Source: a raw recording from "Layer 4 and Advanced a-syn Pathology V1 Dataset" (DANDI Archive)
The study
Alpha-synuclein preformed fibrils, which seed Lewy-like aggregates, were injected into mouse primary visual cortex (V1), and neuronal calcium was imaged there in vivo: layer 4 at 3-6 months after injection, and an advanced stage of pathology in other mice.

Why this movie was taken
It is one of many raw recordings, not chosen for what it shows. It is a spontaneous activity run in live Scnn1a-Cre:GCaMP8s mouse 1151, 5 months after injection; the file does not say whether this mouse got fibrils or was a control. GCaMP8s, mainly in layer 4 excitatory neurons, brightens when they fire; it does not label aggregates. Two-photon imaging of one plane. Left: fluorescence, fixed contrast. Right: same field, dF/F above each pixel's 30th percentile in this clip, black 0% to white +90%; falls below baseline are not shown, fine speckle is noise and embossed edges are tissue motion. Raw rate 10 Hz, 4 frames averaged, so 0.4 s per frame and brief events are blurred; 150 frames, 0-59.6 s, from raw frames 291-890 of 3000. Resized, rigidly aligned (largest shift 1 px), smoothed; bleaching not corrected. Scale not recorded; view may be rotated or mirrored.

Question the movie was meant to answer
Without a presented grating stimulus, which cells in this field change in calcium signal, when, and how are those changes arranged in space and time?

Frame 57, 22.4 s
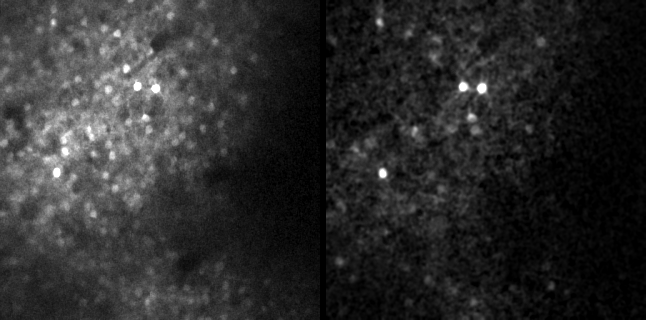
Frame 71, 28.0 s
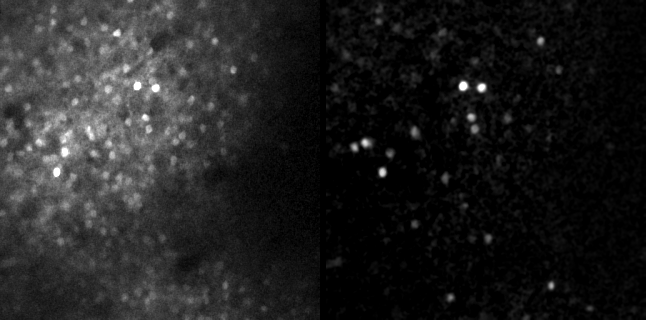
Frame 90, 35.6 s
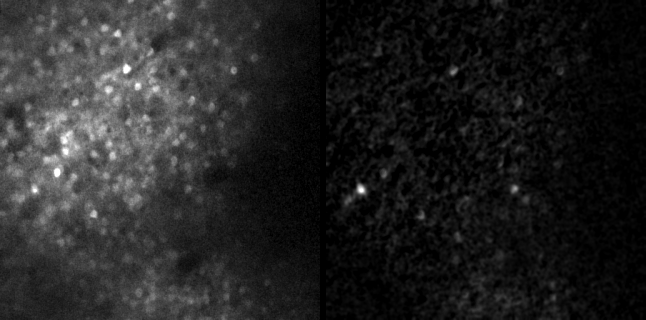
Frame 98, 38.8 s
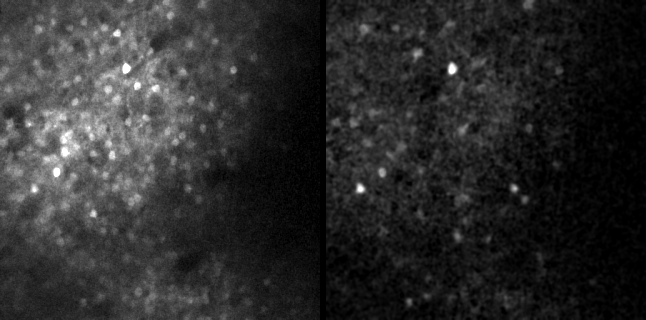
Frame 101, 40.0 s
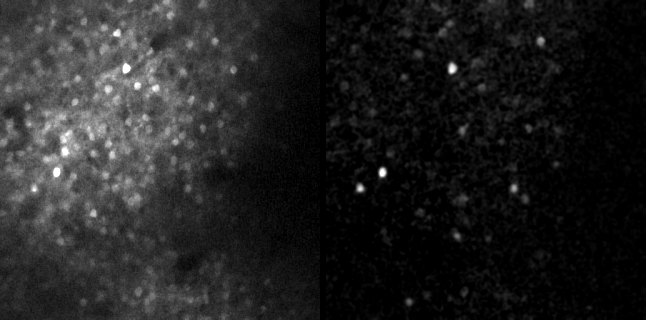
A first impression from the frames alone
The strong ensemble of 22.4-28 s seems to reappear about 20 s later at lower amplitude. Seen: from 44.0 to 47.6 s many modestly active somata sit where the earlier strong set was. By eye these include both upper-pair cells, the upper cell below them, the flank neuron, two flank neighbours and the far-edge soma. Most were faint or invisible at 32-37 s, though the flank neuron and the cell below the pair had fired separately just before 44 s. The match is not complete: the central elongated soma and the lower-patch cell are weak or missing, and new cells join. Inference: a recurrently coupled or commonly driven group may be partly re-engaged. The notes test recurrence for 17.6 versus 59.6 s, a pair open to a focus explanation, but do not follow this pair of episodes. The intervening silence in apparently similar tissue texture makes focus a less complete explanation.

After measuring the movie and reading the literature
Part of an active cell group returns
In one minute of unstimulated activity in mouse visual cortex, 14 of the 32 neurons that brightened together at 22-28 s faded and then brightened again about 20 s later, usually more weakly and among 27 other cells, which looks like the ordinary partial return of a spontaneous cell group.

The tests that would settle the cause cannot be run: there is no depth stack, behaviour or injection status, and only one minute of five is available.

What is seen is a partial return. Of 32 neurons that brightened together at 22-28 s, 14 brightened again at 44-48 s, where about 5 would be expected by chance, or 6 to 7 if cells are shuffled only among near neighbours. All 14 had dropped below half of both levels at 32-37 s. The other 18 did not return, and 27 of the 41 cells in the second episode were new. The first reader's named cells hold up: the upper pair, the upper cell below it, the flank cell, its neighbours and the far-edge soma all pass in the right panel (8 of 8), but only 5 of 8 in the left, where the others are largely clipped. The flank cell never became fully quiet. The elongated and lower-patch cells are weak, as the reader said.

First-group cells rose about four times as much as their neighbours in the second episode, and not significantly more in the preceding six seconds. The similarity survives removal of each cell's activity in other epochs.

It is neither a replay nor an exceptional match. The second episode resembles the activity just before it (0.70) more than the first episode (0.49). Among 28 non-adjacent pairs of epochs this pair ranks sixth, or fifth in the right panel. A scan that rewards a dissimilar gap picks this pair, but picks another after detrending.

Focus is unlikely as the main cause but not excluded. The quiet interval matches both episodes in tissue texture, and the least active cells change far less than the returning cells. Yet tissue outside somata shares some of the change, all nine measured cells show a small displacement in the same direction, and one way of regressing out texture abolishes the similarity.

Averaging, baseline and alignment could not create a second brightening of particular somata; they blur onset order, and the excerpt limits us to two episodes.

The reader's inference of a coupled or commonly driven group is partly supported: shared re-engagement is likely, its cause is untested. Other opened movies show different fields; three of three other spontaneous movies also contain recurring patterns above a simple shuffle, so this looks ordinary. Recurring spontaneous ensembles with partial membership are established in layer 2/3 of mouse visual cortex (PMC8376248). What remains new is one example in mainly layer 4 neurons, with no evidence linking it to alpha-synuclein.

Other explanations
1. Focus or tissue deformation returning. About 12% as main cause; a minor contribution is plausible. For: tissue outside every soma shares some A/B change relative to Q (r = 0.27, against 0.12-0.17 for A with O; same-epoch ceiling about 0.7); the 59 least active cells share a small A/B change (Spearman 0.57; B with O is equally 0.56); in 9 of 9 measured cells the B difference lies slightly further down than the A difference (0.1-1.8 px), although the whole image drifts at most 0.25 px; regressing out three slow texture components fitted to all frames turns A-B to -0.48. Against: those components also carry activity, and fitted outside A and B they leave 0.51, though they do predict much of the B level of several cells; Q is as close in texture to A (0.980) and B (0.984) as they are to each other (0.979); least active cells change with SD 0.03-0.04 while the 14 rise 0.13-0.50 in B; texture component 1 also rose at 6-12 s when A-cells were not bright.

2. Chance overlap of generally active cells. About 7%. Against: local permutation and partial correlations. For: slow signals in one minute give few independent epochs, so all p values are too small.

3. Neuropil or arousal brightening lifting all cells. About 6% as full cause. Neuropil: A +4.9%, B +1.7%, O +2.0%, Q -3.9%. Against: neighbours rise far less, and O has the same neuropil level without the A-cell excess.

4. Processing. Four-frame averaging, a constant per-pixel baseline and rigid alignment of at most 1 px cannot create a second brightening of chosen somata (inference); clipping hides amplitude in the brightest cells, averaging blurs onset order, and excerpting one minute of five limits the test to two episodes.

5. Fibril pathology: cannot tell, injection status not recorded.

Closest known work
Nearest: PMC8376248 (opened). Awake mouse visual cortex layer 2/3; spontaneous ensembles found from similar co-activity vectors against circular-shift surrogates, about 4.6 per 5 min session; 54% of day-1 spontaneous ensembles stable under a rule that lets up to half of the cells change. Same: spontaneous, partial membership, visual cortex. Differs: layer 2/3, GCaMP6, longer recordings, no fibrils. Left as new: only one example in mainly layer 4 neurons in a fibril study, of unknown injection status.

PMC8643497 (opened, passages): striatal fibrils, layer 2/3 somatosensory cortex; more spontaneous activity, higher correlations during whisking but not when stationary. Differs in area and layer; no recurrence test in passages read.

PMC6971207 (opened, passages): layer 4 Scnn1a-Cre imaging in V1, stimulus-driven plasticity; no ensemble recurrence in passages read.

Not opened, search openings only: PMC11015011, PMC9197391.

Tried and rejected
First recurrence scan failed its positive control (shifted clip ends became adjacent) and was replaced. The replacement picks 27.2 and 46.4 s (score 0.34, null 99th percentile 0.21), finds planted recurrences of 0.5 in 5 of 5 trials and at 0.3 in 5 of 5 by position but one with a score no higher than unplanted (0.15), and misses 0.15; after linear detrending it picks 12.8 and 52.4 s instead, so the choice of pair is not robust. Its penalty for similarity in the gap favours A-B; without it other pairs win. Onset order in the 14 cells: rho 0.53, p = 0.049, untrustworthy at 0.4 s. Texture regression is ambiguous. Pearson 0.66 between A and 6-12 s in quiet cells was outlier-driven (Spearman 0.16). No duplicated consecutive frames.

